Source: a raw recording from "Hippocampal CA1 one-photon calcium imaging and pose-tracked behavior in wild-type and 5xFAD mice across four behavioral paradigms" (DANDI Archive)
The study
The collection (201 sessions, 47 mice) was made for asking how CA1 cells represent place, movement, objects and context across days, genotypes and treatments, in open fields and a contextual fear task.

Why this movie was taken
It is session S1, a 5-min first exposure to the fear-conditioning chamber, a week before any shock or injection. Mouse F05 is a freely moving 11-month-old male 5xFAD (amyloid model of Alzheimer's disease), later assigned to MK-801. Neurons express GCaMP6s (AAV, CAG promoter; brighter when calcium rises), filmed through a GRIN lens. Left: fluorescence, fixed contrast. Right: local dF/F above each pixel's 30th percentile, diffuse background removed, black 0 to white +31.1%; field-wide changes show only on the left. The clip starts 8 s into the session and lasts 59.43 s: 178 frames, about 0.33 s apart, each averaging 10 raw frames, so fast changes are blurred. Pixels 2.5 µm; rigid motion correction; no bleaching correction. The animal is not shown. Scored freezing: 22.1-23.7, 27.5-30.9, 31.9-34.2, 47.0-49.2, 51.0-52.3, 56.6-59.4 s. The clip was not chosen for its content.

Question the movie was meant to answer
Where and when does CA1 fluorescence change during first exposure, and does it vary with movement or freezing?

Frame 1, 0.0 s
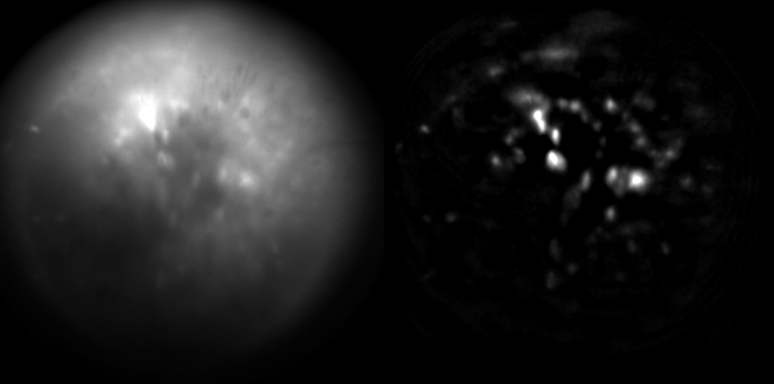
The system is hippocampal CA1 in a freely moving 5xFAD mouse, seen through a GRIN lens. Its pyramidal neurons combine input from CA3 and entorhinal cortex under the control of local interneurons. When a neuron fires, especially in bursts, calcium enters through voltage-gated channels and GCaMP6s brightens, then fades over about a second or more, so each signal outlasts its spikes. In other work, sparse subsets of these cells fire at particular places, and a new context recruits its own ensemble within minutes. Amyloid can disturb this balance, leaving some cells hyperactive and others quiet. This session asks which cells respond to a chamber not yet paired with shock, and whether they follow movement or freezing.

Eight seconds into exposure, with no freezing scored, a sparse population already has raised calcium: a dozen or more compact, soma-sized spots stand above their own low baselines, strongest in a few cells around the centre, while most of the field is quiet. These are probably pyramidal somata, though CAG does not exclude interneurons or glia, and the broader hazy patches are probably neuropil or out-of-focus cells. The uneven raw glow reflects expression, depth and optics as well as calcium. One frame cannot separate novelty, place and movement.

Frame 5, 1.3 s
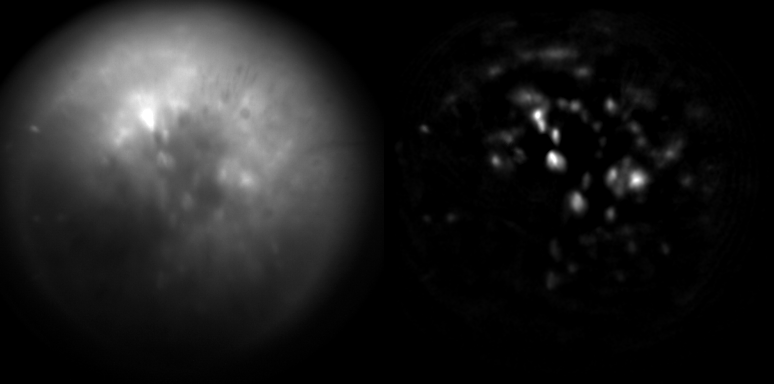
One CA1 cell just below the centre of the field starts a calcium transient. It is barely above its baseline until 0.7 s, then brightens by 1.0 s and further by 1.3 s, and its soma-sized outline also emerges in the raw fluorescence. A rise over a few hundred milliseconds fits a burst of spikes opening voltage-gated calcium channels, with slow GCaMP6s binding stretching the onset. The slim neighbour beside it loses about half its signal over the same interval, probably as calcium is pumped out after earlier firing. So adjacent cells are in opposite phases, which argues against a shared field-wide drive. A fainter spot also appears near the upper edge.

Most of the spots lit at the start already fade, many by a tenth to a quarter, although the display ceiling hides this in the brightest. The raw field dims by about 4% as well. Clearance after earlier firing could explain the fading, but uncorrected bleaching could also lift early frames above baseline, so the first note's count of active cells may be too high. No freezing is scored here, and the cell's trigger, whether place, movement or novelty, remains unknown.

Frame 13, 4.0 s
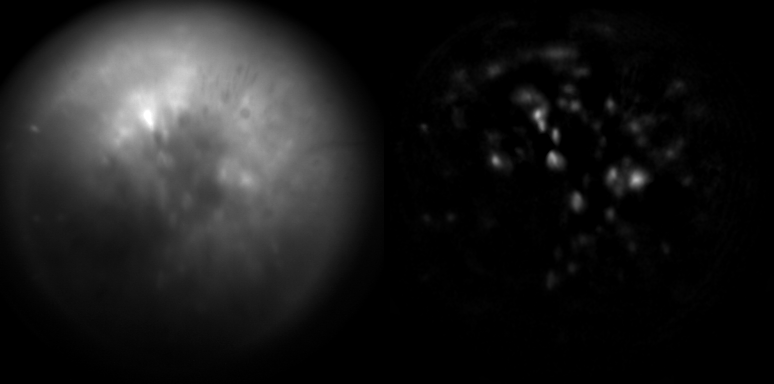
Calcium clearance now outweighs new firing across the active CA1 cells. The cell just below the centre of the field that rose by 1.3 s starts to dim by 1.7 s and fades gradually to 4.0 s, while its slim neighbour falls almost to baseline. A fast rise and slower decay fits a brief burst followed by calcium extrusion and slow release from GCaMP6s, with no strong second burst.

Most of the other bright cells dim together, slowly and without a step. The raw field has lost about 9% since the start, as bleaching or a settling light source would do. Several bright somata lose more than their surroundings, however: about 14–22% of raw fluorescence against 8–11%. Bleaching alone is therefore unlikely to explain them, and some were probably firing before the clip began and are now clearing calcium; a small focal change could add to this.

Two exceptions show that the decline is not uniform: a soma left of the central group holds and brightens slightly, and a faint spot emerges near the upper cells by 3.7–4.0 s, probably from modest local firing. No freezing is scored, so this fading cannot be tied to immobility.

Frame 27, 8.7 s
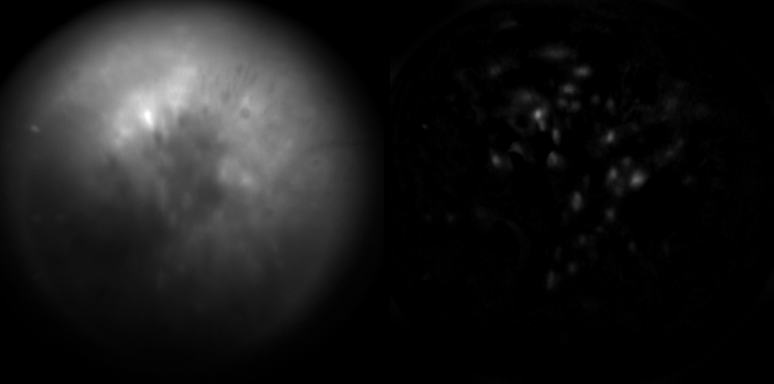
Another CA1 cell fires twice as the rest of the active population keeps declining. This soma, above the right-hand cluster of bright cells, rises from baseline to a modest peak at 5.0 s, dips by 5.7 s, then brightens to more than twice that level by 6.4 s and falls to roughly half by 8.7 s. The two steps suggest a weak burst followed by a stronger one, and the decay over about two seconds fits calcium extrusion and GCaMP6s unbinding. Its neighbours in the cluster below mostly continue to dim, so this was probably a cell-specific input rather than a shared drive.

Left of the central cells, a curved, elongated signal appears by 7.1 s and fades by 8.7 s. It does not look like a soma: a dendrite, neuropil or glial process could produce it, but so could residual tissue motion along a brightness edge. A small upper cell also brightens modestly by 7.1 s.

The slow decline elsewhere still fits bleaching plus decay: by 8.7 s the raw field is down about 13%, while several opening somata are down 20–33%. Cells switch on with no freezing scored, so immobility is not required, but place and movement cannot be separated.

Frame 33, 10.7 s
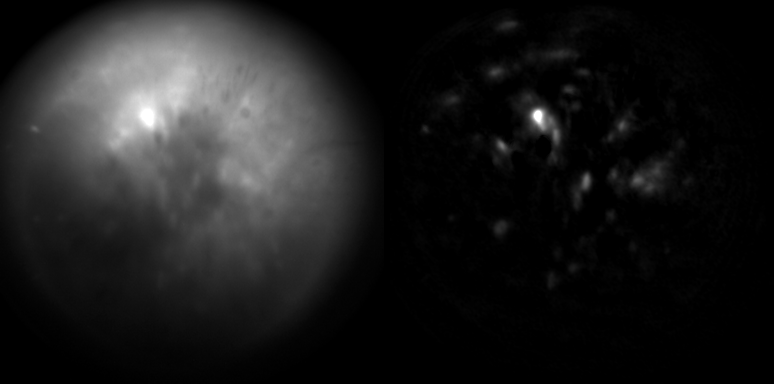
Firing now recruits several CA1 sites in quick succession, interrupting the earlier decline. A slim cell beside the one still faintly lit below the centre rises at 9.4 s, peaks around 9.7–10.1 s and then dims. A soma-sized spot in the quiet lower-left region appears by 9.7 s. The strongest response comes last: the bright soma above the centre climbs from 10.1 to 10.7 s, in raw fluorescence as well, so calcium is probably still accumulating during sustained or repeated bursting. A curved signal beside it brightens in step and could be its dendrite, adjoining cells or scattered light.

Around the right-hand cluster, a diffuse glow spreads without clear soma outlines, probably from neuropil or out-of-focus cells. The staggered onsets suggest partly overlapping inputs rather than one synchronous drive, so the earlier picture of cells switching on singly no longer holds. This happens outside scored freezing, but place, movement and amyloid-related hyperactivity cannot be separated.

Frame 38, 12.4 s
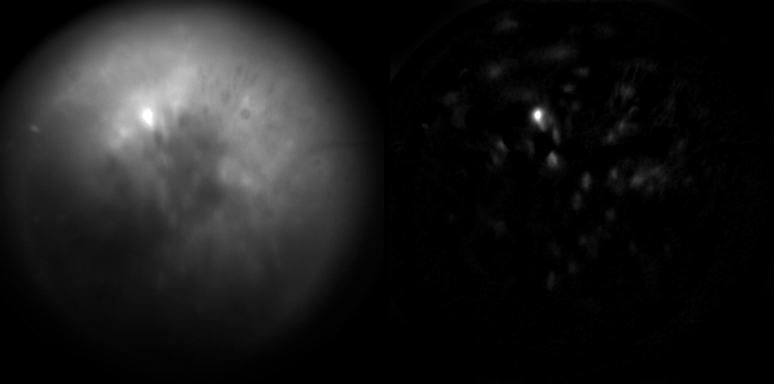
Calcium clearance again dominates, while one compact CA1 cell fires again. The strongly active soma above the centre stays near the display ceiling to about 11.1 s, then its bright area shrinks slowly to 12.4 s, also in raw fluorescence. Little further calcium is therefore accumulating. The slow fall fits a large load being extruded while GCaMP6s unbinds, though some continued firing could prolong it. The curved signal beside it fades too, still consistent with its dendrite or scattered light.

The lower-left spot and the diffuse glow around the right-hand cluster also decline, so that shared activation was transient. Against this trend, a compact cell just below the bright soma is near baseline at 11.8 s, lights by 12.1 s and persists, probably after a short burst. It was among the brightest somata at the start and had faded since, which supports real activity in at least some of the opening set. Its late onset again favours staggered inputs.

Fine streaks among the upper-right structures at 12.4 s look more like slight tissue displacement than firing. No freezing is scored.

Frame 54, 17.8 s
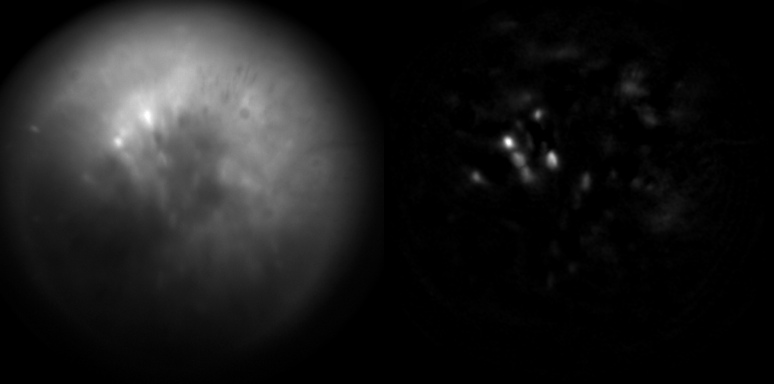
Firing now passes among neighbouring CA1 cells in the central group, each peaking at a different time. A small cell beside the earlier bright soma lights by 13.4 s. A soma at the group's lower left appears by 14.1 s, peaks at 14.4–14.8 s and then fades. The compact cell that lit at 12.1 s dims until 16.1 s, apart from a small bump near 14.4 s, then rises well above its first level by 16.8 s, so it probably fired another, stronger burst. A soma on the group's left edge lights by 17.5 s and is intensely active by 17.8 s, in raw fluorescence too, with a weaker cell farther out and a neighbour just above the lower-left soma.

The first bright soma is still fading, halving in about 3.5 s, against about two seconds for the small cell and the lower-left soma. Continued firing may slow its clearance, but a larger calcium load or indicator level could do the same. Diffuse upper-right patches swell to about 16.8 s and then weaken, probably neuropil or out-of-focus cells.

Such a succession could reflect movement through place fields or changing inputs, but without position neither can be shown. It occurs outside scored freezing.

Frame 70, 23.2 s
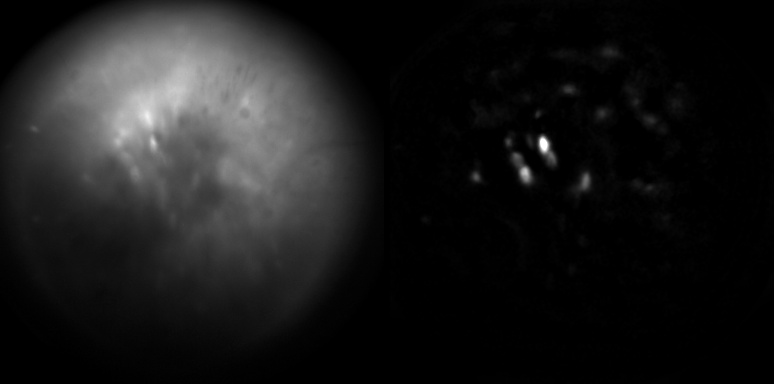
Two CA1 somata in the central group now fire strongly, both before the mouse is scored as freezing. The lower-left soma brightens from 19.5 s, and a cell touching the upper side of the compact cell climbs from a faint signal at 18.5 s. Both are brightest around 21.5 s, and the upper one is also clear in raw fluorescence. Two seconds of build-up, partly in steps, suggests repeated bursts loading calcium faster than it can be extruded. Some close neighbours join: the compact cell rebrightens at 20.1–20.5 s before fading, and the cell just above the lower-left soma rises again to about 21.8 s. Shared input could explain this overlap, although scattered light may add to it. The recruitment is still selective, because the left-edge soma fades throughout and a slim cell between them, lit at 18.1 s, only declines.

Scored freezing begins at 22.1 s, after these rises. The signals then decline slowly, consistent with clearance plus perhaps some residual firing. By 22.8 s, with freezing scored, a slim cell below the centre brightens again, so immobility does not silence CA1. This first bout cannot show whether the earlier firing relates to slowing, place or neither.

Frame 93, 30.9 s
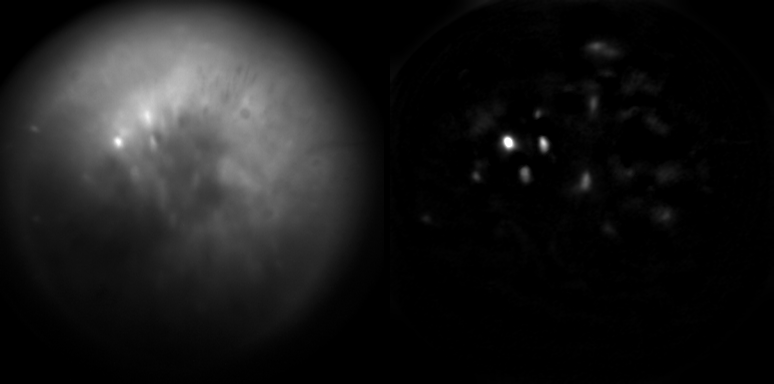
CA1 cells diverge across the second freezing bout (27.5–30.9 s), so immobility has no single effect on the population. Between bouts, several cells fire again. The lower-left and upper central somata lead at 24.8–25.2 s. By 25.9 s the bright soma of 10.7 s, the slim cell below the centre and the spot in the quiet lower-left region follow. The lower-left central soma then fires once more by 26.5–26.9 s. Both central somata fade through the bout, as in the first one, which could mean less drive during immobility or simply calcium clearance after bursts.

The left-edge soma, the one active at 17.8 s, does the opposite. It lights by 25.9 s, climbs again from 27.5 s and is much higher by 28.2 s, in raw fluorescence too, and stays bright to 30.9 s. This stepwise rise fits renewed bursting at freezing onset, but its first burst came while the mouse was not scored as freezing, so a place input held by staying still is equally possible. The slim cell below the centre also rebrightens by 30.9 s. Streaky upper-right texture at 29.5 s is probably slight tissue displacement.

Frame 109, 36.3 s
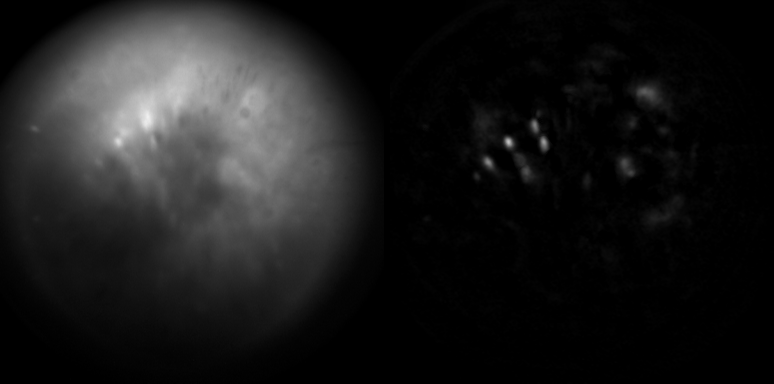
CA1 activity shifts to different cells through the third freezing bout (31.9–34.2 s) and again as it ends. The left-edge soma fades gradually across the bout and beyond, as expected if its strong bursting stopped and its calcium load is being cleared. Its decline spans both states, so freezing alone did not hold it up.

Other sites become active while the mouse is immobile: a hazy-edged signal, probably a slightly out-of-focus soma, lights in the right-hand cluster by 32.6 s, and the lower-left central soma strengthens slightly. A diffuse patch above the centre, already rising by 30.6 s, peaks at 32.2 s, probably from neuropil or deeper cells.

A soma touching the upper side of the lit central cell appears at 33.9 s, just before scored freezing ends, and peaks at 34.2 s. A broader right-hand signal follows at 34.2 s, the central cell rebrightens and an upper-right patch rises by 34.9 s, and an elongated soma beyond the left edge lights at 35.6 s. Body motion rises about fourfold over these seconds and the raw field brightens by about 5%, so resumed movement accompanies most of this recruitment, but the first soma started before freezing was scored as over. Streaks around 34.6 s suggest slight tissue displacement, but cannot account for the lasting somatic signals.

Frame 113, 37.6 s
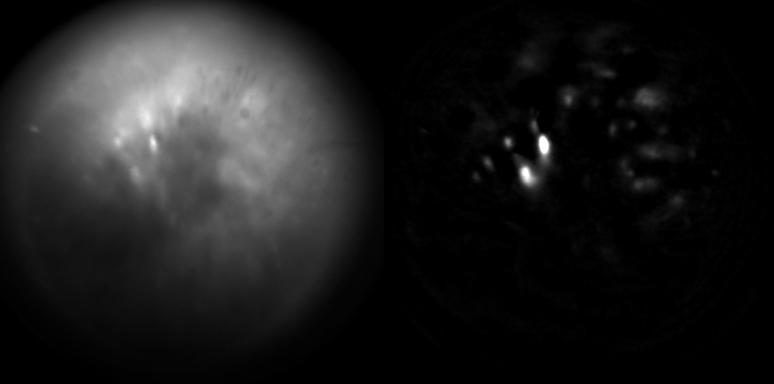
Two CA1 somata in the central group now burst almost together while cells around them clear calcium. The soma at the lower edge of the group, faint at 36.3 s, begins rising by 36.6 s. The lower cell of the touching pair also starts by 36.6 s, jumps by 36.9 s and is at the display ceiling by 37.3–37.6 s. Both brighten in raw fluorescence too. A climb lasting about a second suggests repeated spikes loading calcium faster than it is extruded. The near-coincident onsets could reflect shared input, but the pair's upper cell, the left-edge soma and the elongated soma beyond it all fade, so the drive is selective. The faint glow between the two bright cells could be a dendrite or scattered light.

Farther up, a soma with a hazy halo lights at 36.6 s and persists. The right-hand signal weakens as elongated patches appear around it by 37.6 s, probably neuropil.

This begins over two seconds after freezing ended, while recorded body motion is close to its highest in the clip and the raw field is still brightening. Movement therefore accompanies these bursts, but a new place input would coincide with it and cannot be excluded.

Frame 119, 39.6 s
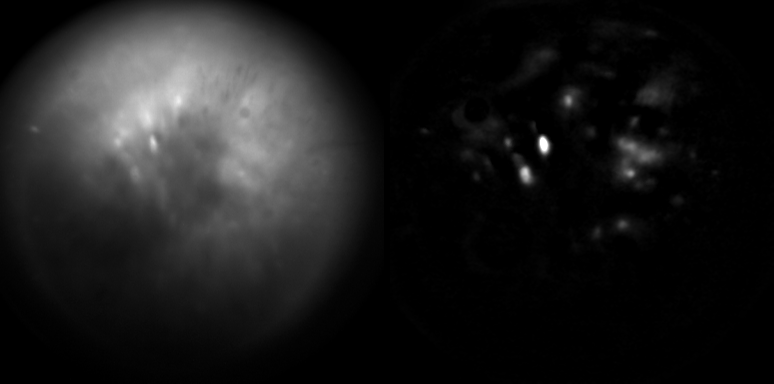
CA1 recruitment moves to the right-hand cluster while the two central somata clear calcium. A compact spot at the cluster's lower edge emerges by 38.6 s and strengthens by 38.9 s, probably a soma firing a short burst. By 39.6 s a broad glow joins it, and this region is brighter in raw fluorescence too. Lacking clear soma outlines, the glow probably mixes neuropil with out-of-focus cells sharing input. Two spots below the cluster and the hazy-haloed soma above the central group also brighten between 39.3 and 39.6 s. That soma had dimmed first, so this looks like renewed firing.

The central pair separates: the lower-edge soma fades steadily after 37.9 s, while its partner stays near the display ceiling and shrinks only slightly, so shared onset did not mean shared duration. The glow between them fades as well.

No freezing is scored. The clustered late onsets suggest a common change in input. The tissue is laterally steady here, so sideways displacement is an unlikely source of the diffuse signal, though a small change of focus cannot be excluded.

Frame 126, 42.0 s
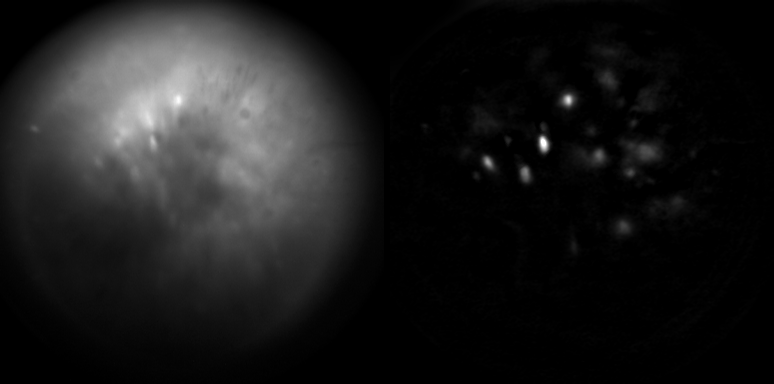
CA1 activity passes from a fading right-hand cluster to single somata, then begins to return around that cluster. The hazy-haloed soma above the central group climbs to a peak near 40.3 s, in raw fluorescence too, then dims slowly. Its renewed burst was therefore stronger than its first. The elongated soma beyond the left edge, first active at 35.6 s, is near baseline at 40.3 s but bright by 41.0 s. It lies about 70 µm from the left-edge soma of the second freezing bout, which is meanwhile fading to baseline. Both bursts of the elongated soma so far came with no freezing scored, and they fit a recurring place or movement input, though neither is shown.

The central pair keeps clearing calcium, its upper-right member much more slowly, so some residual firing probably persists. The right-hand glow falls until about 41.3 s. By 42.0 s a soma-sized spot inside a haze emerges beside it, the spot below rebrightens, and diffuse patches appear above and below, perhaps from shared input to deeper cells and neuropil.

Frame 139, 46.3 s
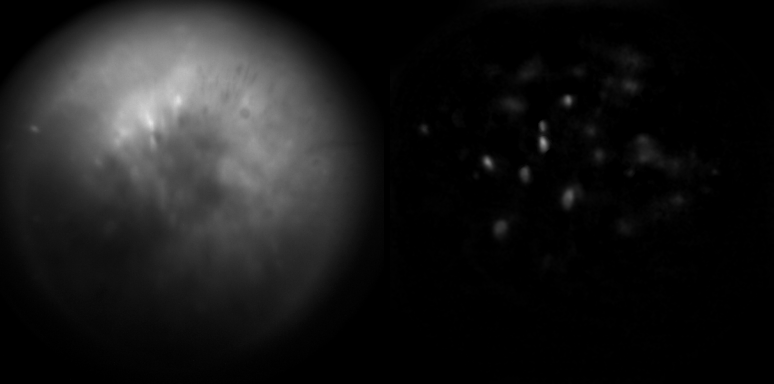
CA1 cells in the central group fire again one after another, and then two cells lower in the field join just before the mouse freezes. The lower-edge central soma, which had been clearing calcium, rebrightens by 43.0–43.3 s. By 44.3 s a soma directly above the lower cell of the touching pair and the elongated soma beyond the left edge have also risen, the latter after dimming. This new upper cell, which had flickered weakly at 42.3 s, lies about 20 µm from the upper cell that fired at 34.2 s, and its site was already bright in the opening seconds. All three then fade, while the pair's lower cell and the hazy-haloed soma mostly keep declining. Renewed bursts in the lower-edge and elongated somata suggest recurring inputs, with onsets too staggered for one synchronous drive.

The right-hand glow swells around 43.3 s and slowly weakens without resolving into clear somata, still probably neuropil and deeper cells.

By 46.0 s a soma just below the centre lights, beside but not overlapping the cells active there early on, and the spot in the quiet lower-left region fires again from a trace at 45.7 s, as it did near 10 and 26 s. Both precede freezing scored from 47.0 s, so immobility did not start them; slowing or place could have.

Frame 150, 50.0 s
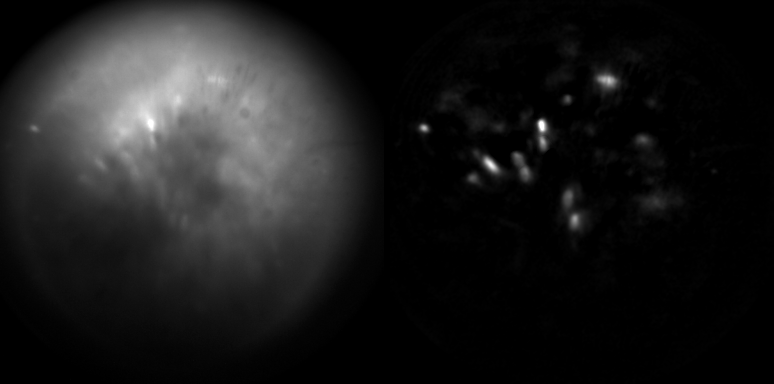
CA1 recruitment is concentrated at the two edges of the fourth freezing bout (47.0–49.2 s). From 46.7 to 47.0 s, the upper cell of the touching pair and the elongated soma beyond the left edge brighten sharply, so their bursts began at or just before immobility. An isolated soma at the far left and a hazy right-hand signal strengthen by 47.7 s. The pair's upper cell then stays near the display ceiling, probably through continued firing, while the elongated soma and the two lower cells clear calcium.

Around the end of freezing, new firing spreads. An upper-right signal, also visible in raw fluorescence, brightens at 49.0 s, just before the scored end. The lower-edge central soma and an adjoining cell, faint at 48.7 s, are clear by 49.4 s. By 50.0 s the elongated soma fires again, the soma below the centre rebrightens, and a second lights just beneath it.

Recruitment also straddled the end of the third bout, so resuming movement or a changed input is a plausible trigger, but some of it precedes the scored end each time and two bouts cannot establish a link.

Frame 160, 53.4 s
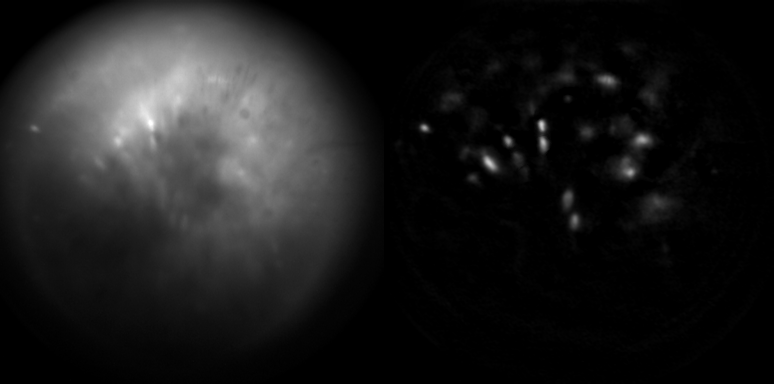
CA1 activity shifts during the fifth freezing bout (51.0–52.3 s) from the cells below the centre toward the right-hand cluster. The two neighbours below the centre peak together at 50.4–50.7 s, before immobility, then dim in parallel to 53.4 s. This fits a shared brief input followed by calcium clearance. The lower-edge central soma and its adjoining cell also fade, while the touching pair's upper cell declines more slowly.

A right-hand soma, faint at 50.0 s, strengthens by 51.7 s while the mouse is still freezing, as does a hazy spot nearer the centre, probably a deeper cell. This early rise shows that resumed movement is not required for all the recruitment.

At 52.0–52.4 s the left-edge soma of the first two freezing bouts fires again after about ten quiet seconds, starting before the scored end. The elongated soma beyond it rebrightens, and a spot lower in the right-hand cluster appears, becoming clear in raw fluorescence by 53.4 s. The pair's lower cell then strengthens, as diffuse patches spread above and to the right, probably neuropil. Recruitment has now accompanied the end of three bouts, but frequent onsets elsewhere make coincidence possible.

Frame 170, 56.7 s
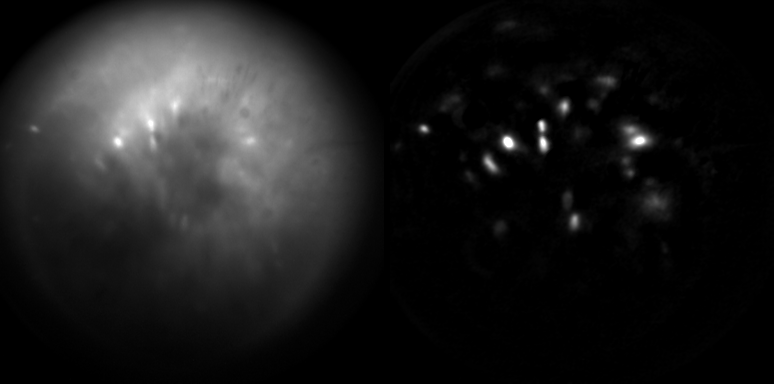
CA1 cells fire in sequence up to the sixth freezing bout, scored from 56.6 s, so most of this recruitment precedes immobility. The touching pair's lower cell jumps to the display ceiling by 53.7–54.1 s and then declines slowly, consistent with a strong burst followed by clearance; its upper cell, which had been fading, bursts again at 54.7 s. Haze beneath the lower cell fades sooner and could be a dendrite or scattered light. The elongated soma beyond the left edge fires again from 54.4 to 55.4 s.

Below the centre, only the lower neighbour rebrightens at 55.1 s while the upper stays dim, so their joint peak at 50.7 s did not reflect fixed coupling. In the right-hand cluster, a soma lights by 54.1 s. The one beside it fires strongly by 56.1 s, in raw fluorescence too, as the lower spots fade.

A soma above the central group appears at 56.1 s, about 20 µm from the hazy-haloed one, which has faded. The left-edge soma starts to rise at 56.1 s and surges by 56.4–56.7 s, close to freezing onset. Slowing, place or altered input could drive these late bursts, but immobility cannot have started most of them.

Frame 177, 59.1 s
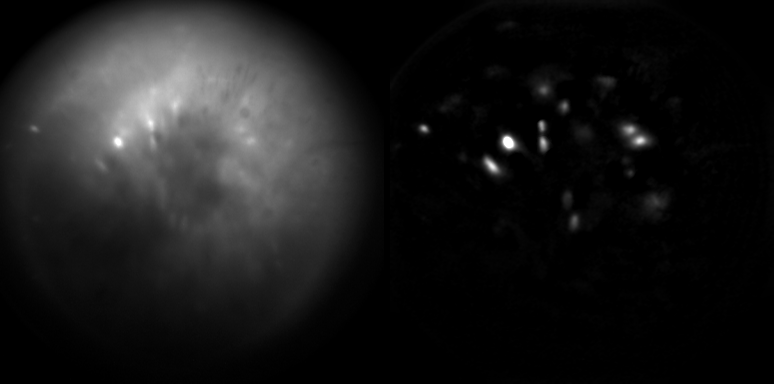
CA1 recruits selected cells well inside the sixth freezing bout, which spans this whole interval, while most of the population clears calcium. The left-edge soma that surged near freezing onset grows brighter to about 57.4–57.8 s, in raw fluorescence too, and only begins to shrink by 59.1 s, probably because bursting continued after immobility began. The faint tail beside it could be a dendrite or scattered light.

In the right-hand cluster, the upper neighbour of the strongly active soma brightens by 57.4 s as that soma dims. A hazy soma above the central group strengthens to 57.8 s. The elongated soma beyond the left edge fades until 57.8 s, then fires again by 58.4 s and peaks near 58.8 s.

Meanwhile the touching pair and the cells below the centre dim, the lower-left spot almost disappears, and the raw field falls by about 6%, so new firing in these cells runs against the general trend. The left-edge and elongated somata have each now fired both in and out of freezing, so movement state alone does not explain their activity. Place or non-spatial input during immobility remains possible.

